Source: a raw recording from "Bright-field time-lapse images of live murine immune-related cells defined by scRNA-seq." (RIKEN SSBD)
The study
The depositors filmed single live mouse cells in bright field (Nikon Ti2-E, 20x objective), then isolated each with an automated cell picker and assigned its type by single-cell RNA sequencing. One set covers three cell lines (T cell, leukemia, hematopoietic progenitor); the other covers primary peripheral blood mononuclear cells (CD4+ T, CD8+ T and B cells).

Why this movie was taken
It is one of many single-cell recordings in the blood cell set, made to pair live images with a sequencing-defined type; it was not chosen for an event. It follows one primary CD8+ T cell. No treatment or stimulus is recorded; medium, temperature and substrate are unknown. Images are greyscale transmitted light in one focal plane: brightness is optical contrast and depends on focus, not a reporter. There are 30 frames, 1 min apart, 0 to 29 min. The field is a 32 x 32 µm crop, enlarged 4x (0.08 µm per pixel as shown), with fixed contrast and no frames dropped or averaged. The crop appears to be re-centred on the cell in each frame (inferred), so travel across the dish cannot be read. Any other cell in view is of unknown type.

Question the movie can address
How do the outline, size and optical texture of this cell behave over 29 min, if they change at all?

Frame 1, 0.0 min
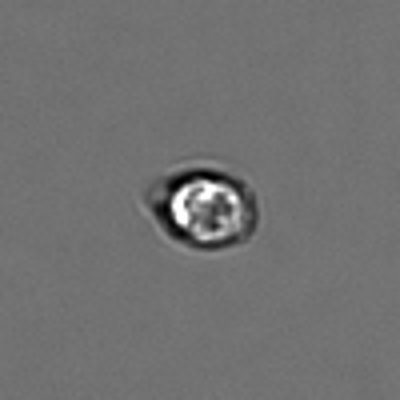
This cell is a primary mouse CD8+ T cell, the lymphocyte that searches for peptide on MHC class I and, once activated, kills infected or tumour cells. In other work, a resting blood T cell is mostly nucleus, wrapped in a thin shell of cytoplasm. Beneath its membrane lies an actin–myosin cortex: tension in that cortex keeps the cell round, while local actin assembly or local weakening of the cortex lets protrusions form. T cells that polarise to crawl usually put a lamellipodium in front and a narrow uropod behind.

No stimulus is recorded, so the recording tests what shape and internal texture the cell adopts by itself over half an hour.

At the start the cell is compact but not at rest as a perfect sphere. Its body is oval, roughly 8 by 7 µm, in the range of a small lymphocyte, and it draws out into a faint, thin point at one end, with a lower-contrast rim of probable cytoplasm at the opposite end. This suggests mild polarity, but one frame cannot say which end leads, or whether the point is a protrusion, a retracting tail or an attachment. The sharp, continuous border argues for an intact cell. The mottled interior probably combines nucleus and organelles with lensing by the thick cell body, so I would not assign individual patches.

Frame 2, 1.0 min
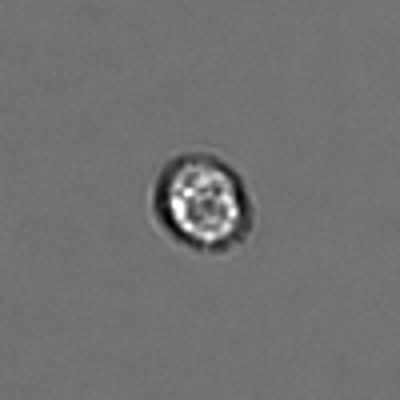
The cell remodels its surface within a minute: the drawn-out point is gone and the body is rounder, close to 8 µm across, so its earlier polarity was short-lived. The simplest reading is that the point was a small protrusion or tail that myosin-driven cortical tension pulled back in. Actin in lymphocyte cortex is known to turn over in seconds to tens of seconds, so one minute is ample time. The body also broadens across its former short axis, as expected if cytoplasm is redistributed without a large volume change, though one focal plane cannot measure volume.

The cell has not become a smooth sphere. On the side roughly opposite the lost point, its margin is now angular and finely notched, perhaps from small ruffles or folds. The interior pattern has rearranged too, with smaller bright spots replacing the broad arc. A loosely attached cell that rolled or shifted in focus could explain that, and could also have hidden the point.

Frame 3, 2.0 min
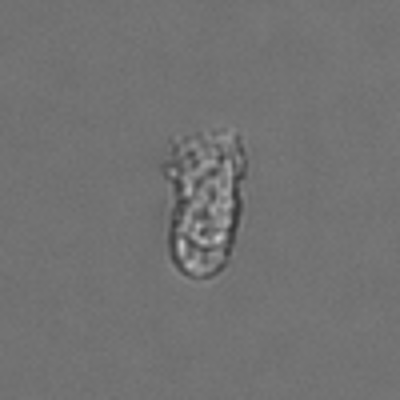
The T cell polarises within a minute and starts to crawl, going from a near-round body about 8 µm across to one roughly 12 µm long and 5 to 6 µm wide, with two different ends. One end is a smooth, rounded cap. The other is ragged and thin-edged, with small side projections, probably folded membrane driven by actin assembly. Judged against the fixed background, the cell moves about 5 µm with the ragged end ahead, so that end is best read as the front and the smooth cap as the rear. Passive drift could contribute, but it would not by itself line up with the new axis.

Inside the smooth cap, a curved boundary bulges toward the tip. It could be the edge of the nucleus, or old cortex left behind a bleb pushed out by myosin-driven pressure; its place at the rear makes a leading bleb less likely. Contrast has fallen throughout, which fits a thinner body, but a change in focus alone could do this. The dimensions require no large volume change. An already elongated cell tipping over from an end-on view could mimic the shape, but not the travel.

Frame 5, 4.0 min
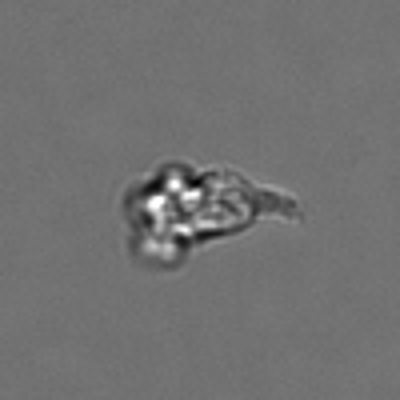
The T cell turns while crawling and rebuilds both ends. It swings its axis roughly a right angle in two minutes, half or more of that in the first. The ragged end stays in front: against the fixed background the cell moves about 3.5 µm and then about 6 µm toward it, curving as the axis turns. That leading end rounds up into several lobes 3 to 4 µm across, and the smooth-capped rear tapers into a thin process 3 to 4 µm long, bringing the cell to about 14 µm.

The lobes are probably blebs or blunt pseudopods filled by cytoplasm that cortical contraction pushes in; their blurred edges and strong lensing suggest thick lobes outside the focal plane. The sharper, low-contrast process trails directly behind, so it is probably a uropod or retracting tail rather than a leading sheet. Apoptotic blebbing remains possible, but travel with the lobes ahead and a tail behind argues against it.

The curved boundary in the rear had already faded at 3 min, fitting a shifted nucleus, a disassembled cortex or a change in focus. Tipping cannot easily explain the new lobes, the process and the directed movement, so active remodelling is better supported.

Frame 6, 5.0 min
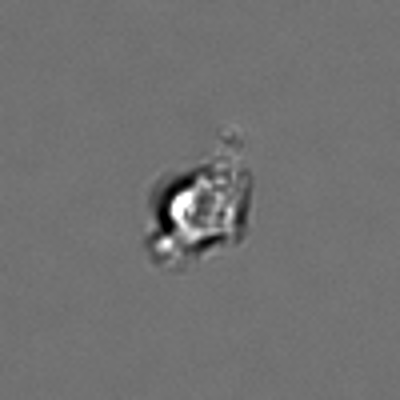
The T cell turns sharply and gathers itself into a compact body within a minute, while moving faster. Against the fixed background it travels about 10 µm, at roughly 80 degrees to its previous heading. The cluster of lobes has mostly merged into one smooth, rounded side, probably because cortical contraction and reassembly of actin under the lobes draw them in. A single knob about 2 to 3 µm wide remains within about 30 degrees of the new heading, so the front was probably moved to one of the lobes. In other T cells, bleb-based movement goes with frequent turning (PMC2808253).

The main body is roughly 8 by 7 µm. Its stronger lensing on the rounded side fits a thicker, rounder cell, though a focus shift would add to it.

The broad process is gone from its earlier side. A fainter, beaded one about 3 µm long projects roughly a quarter turn away and trails the new heading, so it is probably a rear process, either the same tail swung round and thinned or a new one. Beside it, a thin, straight-edged margin may be a small lamella or fold.

Loss of most lobes without visible break-up, together with continued travel, favours reversible remodelling over apoptosis. Passive drift may account for part of the distance.

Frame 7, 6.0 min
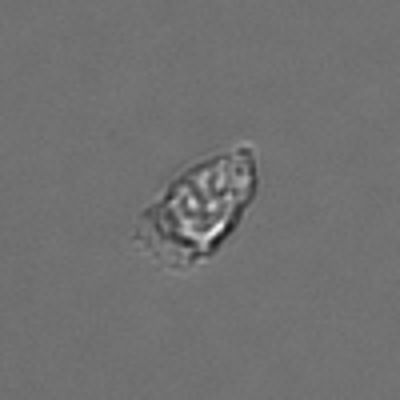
The T cell elongates again and crawls with a fringe in front, going from a compact body of about 8 by 7 µm to roughly 10 by 6 µm. Where the thick knob sat, it now has a faint, irregular fringe reaching 2 to 3 µm beyond the body. Against the fixed background the cell moves about 9 µm toward that fringe, close to the heading of the minute before. The fringe is therefore probably a thin actin-rich lamella at the leading edge, formed as the knob flattened or was drawn in and membrane spread beside it, though collapsed bleb membrane could look similar. At the opposite, trailing end the beaded process is gone and the body narrows to a blunt tip, so the process was probably retracted or absorbed by contraction of the rear.

The strong lensing has given way to a crisp outline and finely mottled interior, which fits a flatter cell, although a change in focus could contribute. The layout and the direction of travel now agree: a lamellipodium ahead and a narrowing rear. A second polarisation, with an intact border and fringe-first movement, strengthens the case for reversible remodelling over apoptosis.

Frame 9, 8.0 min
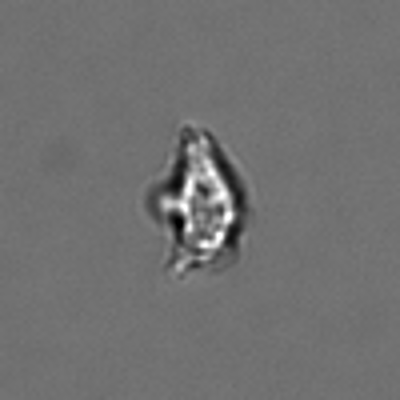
The T cell keeps its fringed front and tapered rear while swinging its axis about 40 degrees, then makes its longest step so far. Against the fixed background it moves about 5 µm in the first minute and nearly 20 µm in the second, both fringe-first, so its polarity has lasted through three successive frames. The second step is at the fast end for a crawling T cell, and passive drift may add to it. The fringe is remodelled on the way, from a broad, faint skirt into a short, ridged process at one corner and a thin veil at the other, probably by continuing actin assembly and folding of the membrane.

By 7 min the cell has pushed out a thick, strongly lensing lobe, 2 to 3 µm wide, beside the fringe; at 8 min a similar lobe sits about halfway along that flank. It may be one bleb or pseudopod shifted rearward as the cell advances, or the first may have retracted and a second formed. A lobe fixed to the dish would have been left far behind, so it travelled with the cell.

The trailing end narrows to a notched tip, probably a contracting uropod. The body is about 5 µm wide and lenses more strongly, through thickening or defocus. Its margin remains continuous.

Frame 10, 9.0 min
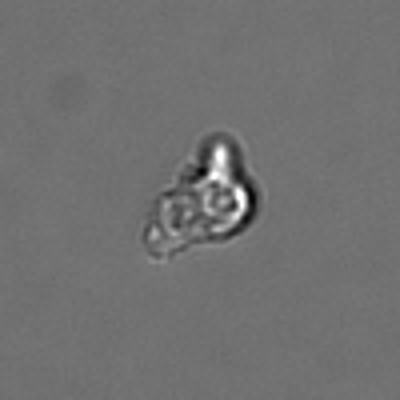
The T cell rebuilds its polarity into three regions within a minute: a thin, finely mottled extension, a thick rounded body and a blunt lobe. The extension lies roughly on the fringed side, so cytoplasm has probably spread into the former fringe. Opposite it, the notched taper is replaced by a strongly lensing lobe about 3 to 4 µm wide and nearly as long. Cortical contraction may have swollen the tapered end into a rounded uropod, or the flank lobe may have swung there, or a new bleb may have formed.

The cell travels about 5 µm toward its former fringe, judged by a shift shared by a faint background smudge and the whole background pattern, so drifting debris cannot explain it. The lobe trails directly behind, which favours a rounded rear. The extension points about 50 degrees to one side of the heading, as if the front were being steered.

A ring-like feature about 3 µm across appears in the thick body, perhaps nuclear deformation or lensing. The lobe remains joined to the cell, with no visible fragmentation.

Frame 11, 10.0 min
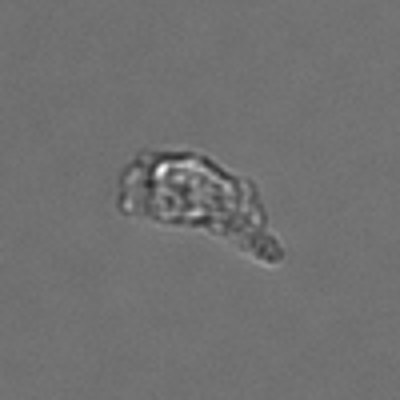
The T cell turns sharply and crawls off with a cap in front, stretching to about 14 µm in three zones: a thin cap, a finely mottled body about 7 by 5 µm, and a narrow, knobbed tail about 4 to 5 µm long. Against the fixed background it moves about 9 µm toward the cap, on a heading more than 120 degrees from that of the previous minute, and the tail trails directly behind. The layout therefore fits the crawling form known for T cells, with a lamellipodium in front, the nucleus probably filling the body and a uropod behind.

The side extension of 9 min lay between the old and new headings, so that pole probably steered the turn and became the cap, swinging by about 50 degrees. The front was moved round while the cell stayed polarised; it did not need to round up first.

The thick lobe is gone. Cortical contraction may have drawn it in, or it may have swung round and thinned into the tail. Its loss without fragments again favours reversible remodelling. Lensing has weakened, fitting a flatter cell, though focus may contribute.

The 3 µm ring did not persist, so lensing or a transient fold now seems likelier than a stable nuclear feature.

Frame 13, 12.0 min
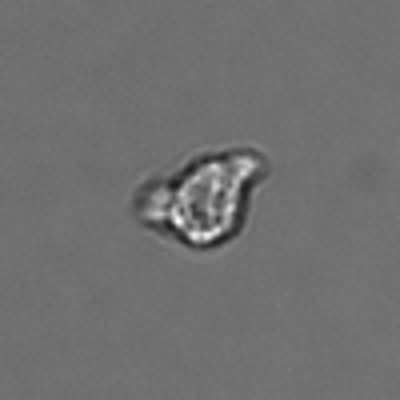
The T cell makes a fast straight run and then turns about 90 degrees as it contracts. At 11 min it is about 15 µm long and has moved about 16 µm cap-first along nearly the same heading, its tail trailing. Its broad cap has narrowed to a faint tip, and the tail has shortened to a knob about 2 µm wide, probably as myosin draws the rear in.

By 12 min that tail is gone and the body has thickened to about 7 by 5.5 µm, with stronger edge lensing. It carries a blurred lobe 3 to 4 µm wide on the former cap side and a tapered process elsewhere, either the swung tail or a new protrusion. The lobe is probably a bleb or blunt pseudopod lifted out of focus. In this second minute the cell moves only about 6.5 µm, with its rounded flank ahead and the tapered process trailing. The old front has therefore become a side lobe, and the lead has passed to another part of the cortex. The faint background smudge and the rest of the background shift together, so this is not drifting debris.

Two ringed spots at 11 min do not persist, so they could be shifted vesicles or lensing.

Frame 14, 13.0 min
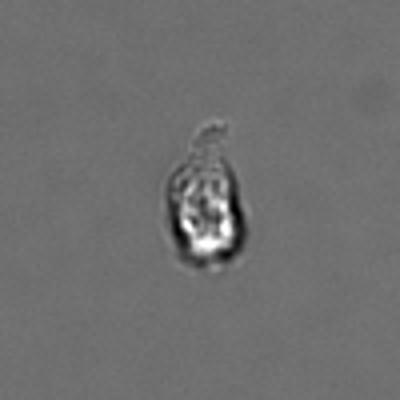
The T cell absorbs its side lobe and simplifies to one axis within a minute: a thick, rounded body about 9 by 6 µm with a single thin, hooked process extending about 3 µm from the opposite end. Cortical contraction probably emptied the lobe back into the body, another reversal without fragments. The tapered process has either swung about 45 degrees and thinned, or been replaced.

The faint background smudge and the whole background pattern shift about 6 µm toward the process side, so the cell has again moved with its rounded end ahead and its process behind, on nearly the heading of the previous minute. The step is twice as long as the process, so the process was carried along or newly formed; it is more likely a uropod than a leading sheet or a fixed tether. Drift of the whole cell in the medium could add to the movement.

Lensing is strongest at the rounded end, perhaps because contraction of the rear pushes cytoplasm or nucleus forward, making that end thicker. Tilt or focus could contribute.

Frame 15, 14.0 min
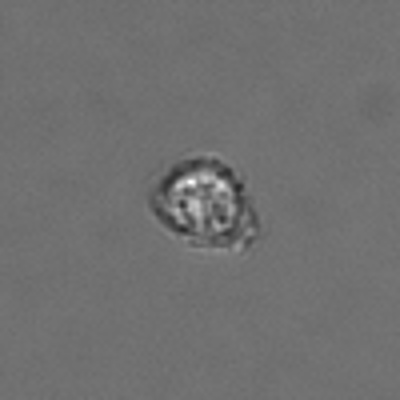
The T cell loses its elongated polarity within a minute, rounds up and stops. The 9 by 6 µm body becomes about 7 µm across, and the hooked process is gone, leaving a smooth, thick-edged margin on that side. Retraction of the tail by myosin-driven contraction would explain this, although the process could have swung beneath the body.

The cell is already asymmetric again. On the formerly rounded side, a thin, low-contrast skirt extends 1 to 2 µm beyond the body, ending in a small beaded corner. This is probably a new actin-rich lamella or a membrane fold, but a swung, collapsed tail remains possible.

Against the background the cell shifts less than 1 µm, after more than 6 µm in each of the previous two minutes. Rounding therefore coincides with a pause, as between runs of crawling in other T cells. Steady flow in the medium would not explain that change. Lensing weakens even though the body has rounded, which suggests a focus shift rather than simple flattening.

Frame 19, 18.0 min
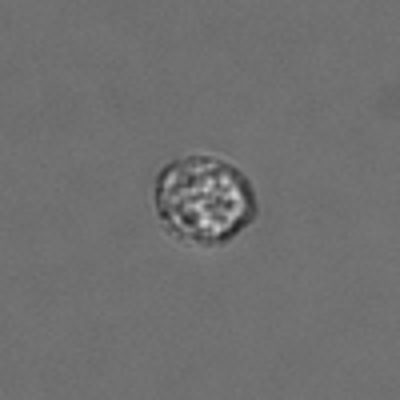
The T cell makes one more protrusion, then loses its polarity and stays compact for three frames, its longest rounded spell so far. At 15 min a ragged, tapering extension reaches 3 to 4 µm beyond a 7 µm body, probably the earlier skirt spread outward and swung round, so the rounding at 14 min was only momentary. By 16 min the extension is gone. Myosin-driven cortical tension probably drew it in, though it could lie folded over the body.

The background smudge shifts only about 1 µm or less each minute; if it is stationary, the cell has stayed nearly in place throughout. One extension formed without clear travel, perhaps because it failed to grip the substrate.

The cortex remains active: the body changes from about 7 by 8 µm to nearly circular, then to 8 by 7 µm with a blunt corner and a ragged margin opposite, perhaps early repolarisation. A 3 µm ring at 17 min is gone by 18 min, again suggesting lensing or a transient fold. The continuous border and lack of fragments fit a pause better than death, but the frames cannot exclude declining health.

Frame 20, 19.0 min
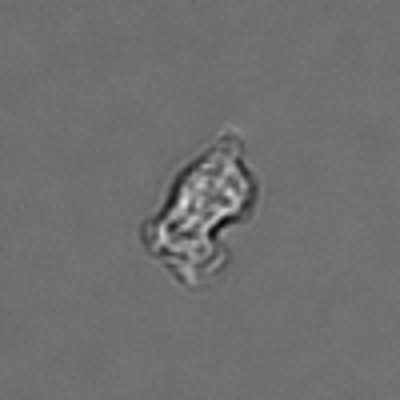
The T cell ends its compact spell by polarising and crawling again. Within a minute it goes from about 8 by 7 µm to roughly 13 µm long, with a body about 5 µm wide. At one end it spreads a folded, thin-edged fringe about 6 to 7 µm across, with curved ridges and a small side lobe. Actin assembly probably drives these ruffles, though gathered membrane could look similar. The opposite end narrows to a faint knob about 2 µm wide, perhaps a forming uropod.

The background smudge has left the view, but the rest of the background shows that the cell moved about 7 µm toward the fringe. The fringe is therefore in front, probably as a ruffling lamella, with the knob behind. Travel resumes in the same minute as polarity, and within about 30 degrees of the heading held before the pause.

The fringe lies roughly where the margin was already ragged at 18 min, so that site was probably an early stage of this polarity. One flank is pinched in just behind the fringe, as expected if local cortical contraction pushes cytoplasm toward the ends. Vigorous reshaping with renewed travel makes the compact spell look more like a pause than declining health.

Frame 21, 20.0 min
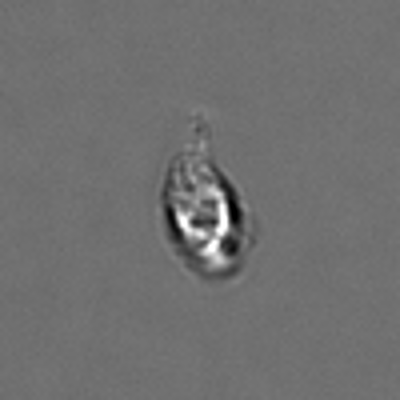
The T cell makes a long run with its thick, rounded end in front, staying about 13 to 14 µm long as its axis swings roughly 40 degrees. Against the fixed background it moves about 17 µm, within about 35 degrees of the previous heading, with the thin process trailing exactly behind. The leading pole has changed form: the folded fringe gives way to a smooth, thick, rounded end, and the waist behind it fills out to a body about 10 by 6.5 µm. Cortical contraction nearer the rear probably drove cytoplasm, perhaps with the nucleus, into the former fringe. A faint veil about 1 µm wide beside the rounded end may be its remnant.

The rear knob becomes a thin, beaded process about 3 to 4 µm long. The cell has moved several times that length, so the process was carried along and is more likely a uropod than a tether fixed to the dish. Fine mottling near it and strong lensing at the rounded end suggest a low tail and a thicker, possibly raised body, though tilt would look similar.

The layout and direction match 13 min, when the rounded end also led. Passive drift may lengthen this step. The dark spot, about 1.5 µm wide, could be a fold or lensing.

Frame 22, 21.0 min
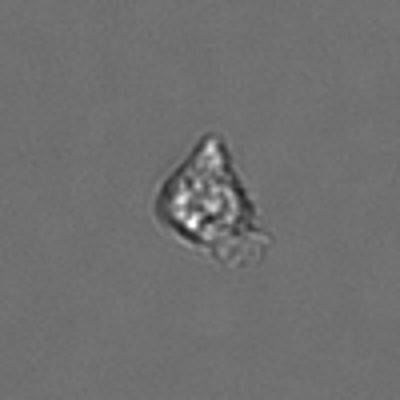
The T cell keeps its heading and spreads a new sheet at the front while drawing in its trailing process. The beaded process is gone and that rear pole is now a smooth, blunt taper, as expected if myosin-driven contraction pulled the tail back into the body. Overall length falls from about 14 to 11 µm, while the body broadens to nearly 8 µm. Against the fixed background the cell moves about 11 µm with the taper behind, almost exactly along its previous heading.

From one corner of the leading, formerly rounded end, a faint, ridged veil now reaches 2 to 3 µm out and spans 4 to 5 µm. It is probably an actin-rich lamella with folds, though collapsed membrane is possible. It lies close to the narrow veil at 20 min, so that veil may have been its early stage rather than a fading remnant. It sits toward one side of the front, as if it could steer a turn.

Lensing weakens sharply and the dark spot does not persist, fitting a flatter cell or a focus shift. Layout and travel agree on a lamellipodium ahead of a contracting rear, so the ends keep their roles though their shapes change.

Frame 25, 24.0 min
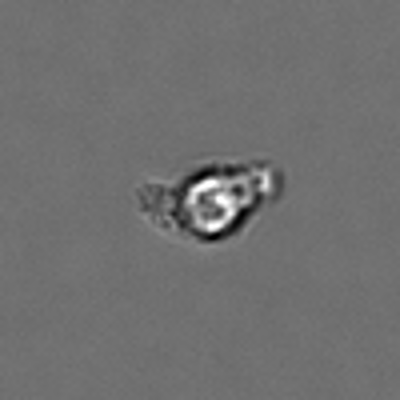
The T cell slows, rounds up and repolarises in three minutes while keeping the same front side. By 22 min the veil has widened into a ragged, mottled fringe and the low-contrast cell is about 12 µm long, as expected if actin assembly spread and flattened it; the cell moves about 4 µm toward that fringe, turning to that side. By 23 min the fringe is gone and the cell is a compact, angular body about 8.5 by 7 µm, probably drawn in by cortical tension, and it moves less than 2 µm.

By 24 min it has a thin, granular veil about 3 µm long at one end, a thick 6 µm body, and a tapering neck with a blunt knob about 2 µm wide at the other. Against the fixed background it moves about 6 µm with the knob ahead and the veil behind. The granular veil is therefore more likely a spread or folded rear than a lamellipodium, and the knob a blunt leading pseudopod or bleb.

The knob lies on the side where the fringe had been, so rounding interrupted travel without reversing it. The strong lensing fits cytoplasm gathered into a thicker body, or defocus. The cell remains in one piece, so reversible remodelling still fits best.

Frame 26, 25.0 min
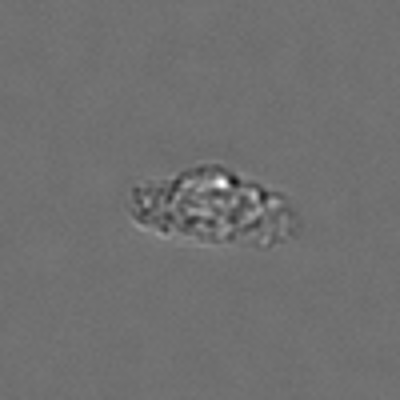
The T cell flattens and spreads at both ends within a minute while still edging forward. Against the fixed background it moves about 3 µm on the same side as before, so the two thin ends have different roles despite looking alike. In front, the neck and thick knob are replaced by a faint, ridged fringe about 3 µm long and 4 µm wide. The knob may have emptied into the body while a lamella spread, or it may be a collapsed bleb whose slack membrane has wrinkled.

Behind, the granular veil stays on its side, about 3 µm long, and gains a clearer rim and coarser mottling. It is probably a flattened, folded rear rather than a rival front, although two weak fronts pulling against each other would also slow the cell.

The cell is now about 13 to 14 µm long, and its strong lensing has given way to a finely mottled body, fitting a thinner cell, though focus may contribute. A paired bright and dark spot on one flank is probably a small, thick fold or bump. Its slow advance shows that a long outline alone does not ensure a fast run. No fragments have separated.

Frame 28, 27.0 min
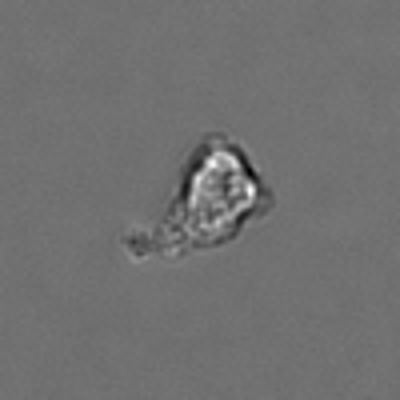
The T cell draws in both thin ends and stops, then sets off again with a single tail behind it. By 26 min cortical contraction has probably drawn both sheets into a body about 8 by 7 µm, and against the fixed background the cell moves less than 1 µm. It leaves a spike about 2 µm long, joined to the body by a faint web, and a narrow skirt roughly a quarter turn away. The spike could be a retraction fibre or a new protrusion.

By 27 min the spike is gone and the cell has moved about 12 µm. A granular, knobbed process about 5 µm long trails from nearly the opposite side, so it is more likely newly formed than a swung spike. Its position behind the moving body makes it probably a uropod rather than an extending pseudopod, and it lies on the side where the granular veil trailed at 25 min. The thick, angular body, about 9 by 6 µm, lenses strongly, as if cytoplasm had gathered there, though defocus may add to this. Small, faint flaps at its apex and flank are probably blebs or folds.

The new heading is within about 40 degrees of that at 25 min, so front and rear sides were kept through compaction.

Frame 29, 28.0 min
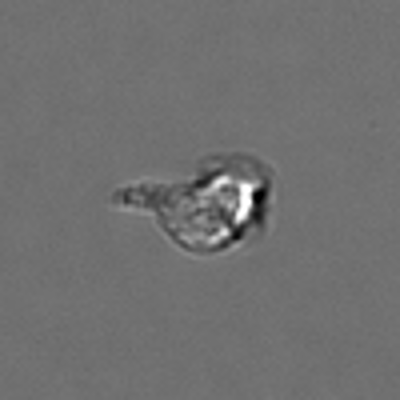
The T cell keeps its single tail for a second minute of travel and builds a broad cap at one side of its leading half. Against the fixed background it moves about 8.5 µm, close to its previous heading, with the tail trailing, so this polarity is developing rather than being dismantled at once. The granular process, now about 4 µm long and 2 µm wide, is straighter and less knobbed, as if cortical tension were drawing it in and smoothing it; this fits a uropod. It has swung about 40 degrees.

The small apex flap probably widened into the cap, a smooth, faint dome about 6 µm across and 2 µm deep. A bleb inflated by contraction-driven pressure fits its round outline and the body edge still visible beneath it, but a lamella spread by actin assembly is also possible. The cap sits roughly 65 degrees to one side of the direction just travelled, so it is not clearly the front.

Lensing is concentrated beside the cap on the leading side, probably where the body is thickest, though tilt could contribute. Passive drift may add to the distance, but a tail held directly behind fits crawling better. No fragments separate.

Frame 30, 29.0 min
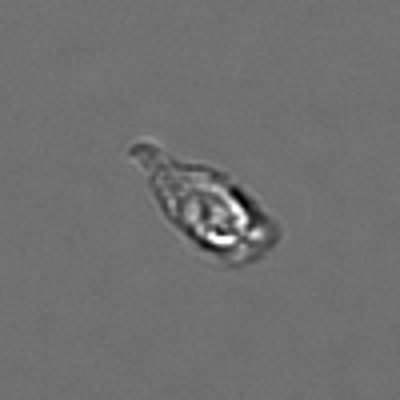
The T cell carries its polarity into a third minute and straightens it into one axis, with an outline now about 14 µm long and 6 µm wide. The tail has turned about 40 degrees and shortened to a smooth, hooked process about 3 µm long, while the adjoining body tapers into it, as expected if myosin draws a uropod inward.

The cap, about 5 to 6 µm across and 2 µm deep, now lies almost directly opposite the tail. The cell has probably moved about 17 µm with the cap ahead, turning about 50 degrees; the background match is weaker for this long step, so its length is less certain. The cap has shifted farther round than the tail, so whole-cell pivoting alone is not enough: the front was probably steered round, or one cap retracted and another formed. Bleb and lamella both remain possible.

An oval contour about 5 by 4 µm in the thick region behind the cap could be the nucleus, though lensing could draw it.

Over 29 min this cell repeatedly built and dismantled polarity without visible fragmentation, travelling when polarised and pausing when compact. That favours a live, crawling cell, although passive drift may have lengthened some steps.

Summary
This CD8+ T cell behaves as a spontaneously crawling cell that alternates between polarised runs and compact pauses. Actin assembly probably spreads thin sheets, while myosin tension in the cortex probably rounds the body, retracts tails and inflates blunt lobes. No molecule was labelled, so these roles come from other work.

The cell began as a compact oval with a small point (0 min), rounded up (1 min), then elongated and moved with its ragged end ahead (2 min). It formed leading lobes by 4 min, turned sharply by 5 min and ran fringe-first at 6–8 min. It turned again and stretched to about 14–15 µm, cap-first with a tail behind, at 10–11 min, then led with its rounded end at 12–13 min. It stayed nearly in place from 14 to 18 min, compact except for one brief extension. It polarised and ran again at 19–21 min, compacted at 23 and 26 min, and from 27 to 29 min travelled with a tail behind and finally a cap in front. It never visibly fragmented.

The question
The outline changes repeatedly, often within a minute, between compact (1, 14, 16–18, 23, 26 min) and polarised forms (2–4, 6–13, 19–22, 24–25, 27–29 min). Its longest dimension ranges from about 7.5 to 15 µm, but one focal plane cannot show whether volume changes. Texture alternates between strong lensing (0, 13 min) and crisp, fine mottling (6, 21 min). Thickening may contribute, but a round B cell in the same dataset shows similar swings with an almost constant outline, so focus alone can produce them. Internal rings and spots were mostly transient, so they cannot be assigned to organelles.

The crop follows the cell, but the shift of the fixed background reveals travel: about 200 µm of path in 29 min, averaging nearly 7 µm per minute. T cells in lymph nodes average over 10 µm per minute (PMC4865483).

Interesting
First, shape and travel go together. Steps ending in a compact form were under 2 µm; nearly all others were 3 to 20 µm, along the long axis, with any narrow tail usually behind. Confidence is high for the association, moderate that all travel is crawling: a round B cell in another recording drifted up to 19 µm per minute, in the direction of many of this cell's steps. Imaging with fixed beads and non-motile cells in the same field would separate drift from crawling.

Second, pauses did not reset direction. After the pauses around 14–18, 23 and 26 min the cell resumed within about 40 degrees of its earlier heading, while its sharpest turns (into 5, 10 and 12 min) came during travel, with thick lobes present just before or during them. In other T cells, bleb-based movement turns often (PMC2808253). Three events of each kind make this a hypothesis; faster imaging of myosin and actin, with and without ROCK inhibition, would test it.

Third, either kind of protrusion may lead: thin, ridged sheets (6, 21 min) or smooth, rounded ends and lobes (4, 13, 20 min), perhaps lamellae and pressure-driven fronts. A thin granular sheet can also trail (24–25 min), so appearance alone does not identify the front. Confidence is moderate on position, low on mechanism. Fast three-dimensional imaging of membrane and actin would distinguish them.

